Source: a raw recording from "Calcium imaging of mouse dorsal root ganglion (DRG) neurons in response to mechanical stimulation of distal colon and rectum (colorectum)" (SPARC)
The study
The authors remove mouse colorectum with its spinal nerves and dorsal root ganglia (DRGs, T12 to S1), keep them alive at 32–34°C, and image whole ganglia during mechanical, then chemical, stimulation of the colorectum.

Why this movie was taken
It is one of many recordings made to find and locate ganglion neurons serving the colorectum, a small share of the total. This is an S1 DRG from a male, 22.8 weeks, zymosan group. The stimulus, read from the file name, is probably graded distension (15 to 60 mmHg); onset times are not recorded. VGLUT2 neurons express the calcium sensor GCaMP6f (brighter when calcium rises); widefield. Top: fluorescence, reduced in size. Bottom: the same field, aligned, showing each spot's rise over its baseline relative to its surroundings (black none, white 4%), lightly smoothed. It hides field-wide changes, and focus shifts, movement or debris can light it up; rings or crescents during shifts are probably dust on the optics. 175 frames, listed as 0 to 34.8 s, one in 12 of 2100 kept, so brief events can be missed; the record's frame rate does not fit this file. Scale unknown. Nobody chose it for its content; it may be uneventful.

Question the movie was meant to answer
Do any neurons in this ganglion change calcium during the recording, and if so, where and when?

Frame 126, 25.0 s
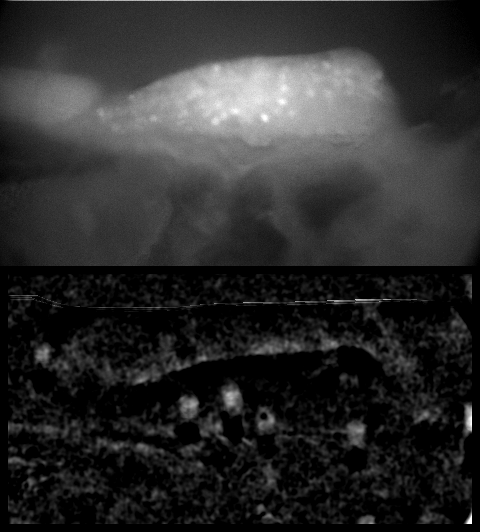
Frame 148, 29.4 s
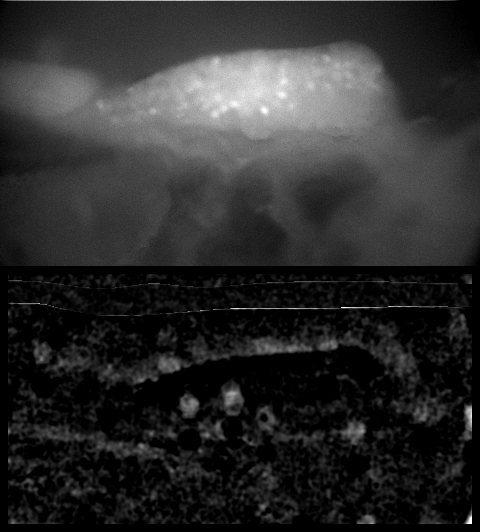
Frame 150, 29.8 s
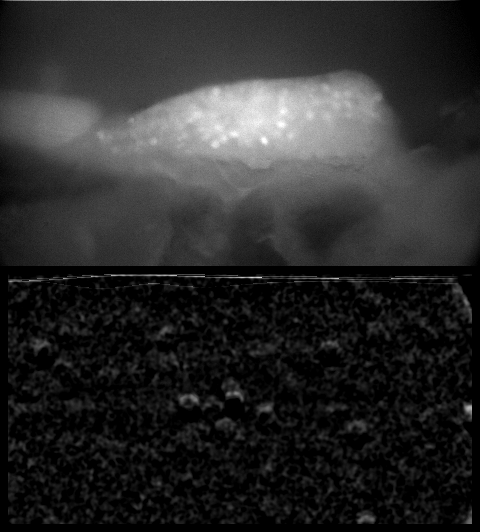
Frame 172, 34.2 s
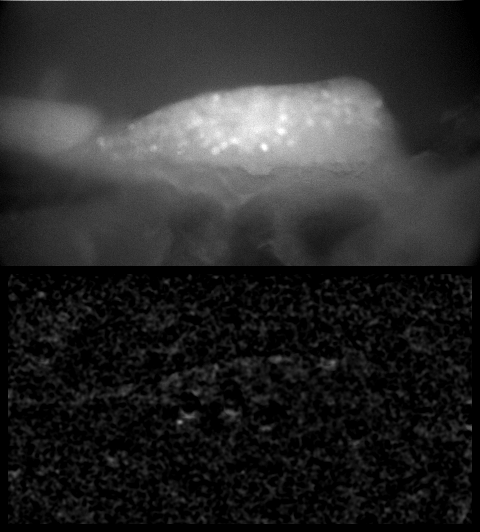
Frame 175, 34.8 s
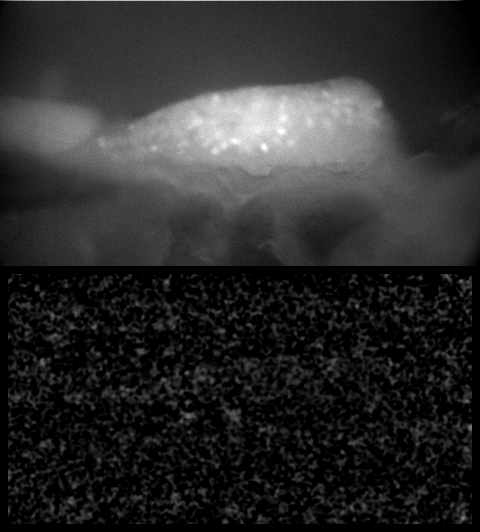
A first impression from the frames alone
A neuron fires a brief, isolated burst almost four seconds after the strongest load is released. Seen: a compact, soma-sized rise starts near 32.8 s, peaks at about 8% at 33.4 s, halves by 33.8 s and is a trace by 34.6 s. The ganglion is then almost still, and the adjoining crescent and neighbour hardly change. This is the cleanest calcium event in the movie. Known: GCaMP6f brightens with spike-driven calcium entry and dims over about a second. Inference: the cell could fire spontaneously, fire as an after-discharge while the tissue slowly recoils, or respond to a gut contraction that follows emptying. Notes report no clear event in this cell in three other recordings of the ganglion, so a stimulus history effect stays open.

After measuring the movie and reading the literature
One nerve cell flashes after gut pressure ends
In a mouse sensory ganglion still attached to the colon, one small nerve cell gave a single clear calcium flash about three seconds after the strongest of four apparent colon stretches was released, but because it happened only once it cannot be told from ordinary spontaneous firing.

One cell fired one calcium event, after one of four releases, in the only distension run that shows it in focus. What caused it is untested: there is no pressure trace, no repeat at this focus, no nerve block and no full-rate trace.

The flash itself is real. In the raw fluorescence, after aligning the ganglion, a faint small soma near the lower margin brightens from 32.8 s, peaks at 33.4 s and is nearly at baseline by 34.8 s. The peak is 7.7% over its surround with a 3-px radius and 12-15% with a tighter one; it decays with a time constant of 0.50 s and lasts 1.5 s at quarter height. The authors report 1.31 s in this preparation. Tissue is almost still, the surround is flat, and the crescent and nearby spots change by 1.1% or less, in both directions. Spatial reduction and keeping one frame in 12 could not create this, though they limit timing to 0.2 s. The slow rise suggests several spikes (inference).

The link to release is not shown. Displacement marks four loads of about 5 s, as in the published protocol. The cell starts some 3.3 s after the last. It did nothing above 3% in any load, which argues against after-discharge. Its silence after the earlier releases is weaker evidence: those gaps last only 1-2 s, so this delay would fall inside the next load, where a +1.5% deflection after the first release is probably dust but not proven so.

Sporadic firing is the simplest reading, at about 60%. One random event lands in the final unloaded stretch about one time in seven. Spontaneous transients in ganglion neurons, and ongoing colonic nerve activity, are in print. Another S1 spot gives small rises before stimulus onset in two of four runs, but it is dim and its largest peaks fall within loads 3 and 4, so it is poor support.

One observation keeps a gut-driven cause open. In the L6 distension run of the same mouse, a different neuron is raised at release and climbs again to 7.4% at 34.0 s in still tissue. It also rose from 12.5 to 22 s and began its later rise before release, so its timing is loose.

The other S1 recordings cannot settle it: two have the cell out of focus and one is shear. Lyr1 and Lyr2 look like separate runs, from shared dust and different shear motion, although the distension motions match closely.

I found no mention of such an event in the parts of the source papers read. Whether the cell serves the colon is unknown. This is a genuine, ordinary single event.

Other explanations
1. Gut contraction after emptying: about 19%. For: an L6 neuron of the same mouse, in a separate run, reaches 4-5% at 29.8 s and climbs again from about 32 s to 7.4% at 34.0 s, in still tissue. Against: that cell was also up from 12.5 to 22 s, across load and rest, and its rise began at about 29.2 s, before release; no sudden S1 displacement at 32.6-33.4 s. Untested: pressure.
2. After-discharge or delayed effect of the strongest load: about 13%. For: follows only the largest step. Against: no event during that load and 3.3 s of silence after it.
3. Slow recoil of ganglion or nerve: about 5%. Against: drift at onset is at most 0.15 px per frame; faster recoil earlier evoked nothing.
4. Optical or display artefact: about 3%. Against: seen in the raw panel, soma-shaped, stationary, calcium-like decay.
Under every rival, whether this cell serves the colon is untested.

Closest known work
Nearest opened: PMC11017743 (opened in part). Spontaneous GCaMP6s transients in L4 ganglion neurons in vivo, silenced by lidocaine; 7.9% of neurons in saline controls, 17-24% after mBSA. Same: spontaneous transients in single ganglion neurons. Differs: in vivo, paw/joint, slower indicator. Left as new: only a single, uncaused example in an S1 ganglion attached to the colon.
PMC7991386 (opened): same preparation, indicator and 5-s steps; single-spike transients above 3.5% lasting 1.31 s. Differs: evoked responses only in the parts read.
PMC6513768 (opened): same group, 791 colorectal neurons, 8.3% in S1; above 3% per spike, back to baseline in 1-2 s. Differs: evoked responses only in the parts read.
PMC4676135 (opened in part): rat colonic nerve ex vivo, low irregular spontaneous activity. Differs: rat, multiunit.
PMC3791392 (opened in part): mouse colon afferent endings, ongoing transients under maintained stretch. Differs: endings; no release.
PMC3330779 (zymosan sensitization of colorectal afferents, most relevant to this group): not in the open collection, so unread.

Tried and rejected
Bottom panel as evidence: rejected, it saturates at 4%.
Lyr1_2d as a simultaneous second view: motion matches at 0.6 s lag; no blurred event at the matching time (0.39 against SD 0.20). Dust and unmatched shear runs favour a separate program-timed run, not proven.
Deflections of this cell of about +1.5% in load 2 (13.0-14.6 s, about 3-4.6 s after the first release) and -1.5% in load 3: probably dust or vignetting passing as tissue shifts (inference). The first falls at the same delay after a release, so a small response there is not excluded.
First whole-ganglion scans: a check is dominated by load artefacts; a check failed to rank the known event and was discarded. The corrected scan ranked it first (z 9.8, next 5.1) and found the L6 cell (z 9.3, next 5.8); maxima elsewhere were 5.5 (Lyr1_2d), 5.1 (Lyr2_3s) and 5.3 (L2).
Injection recovery in the Lyr1 movies overstates power, because the cell is out of focus there.
A failed script was rerun.

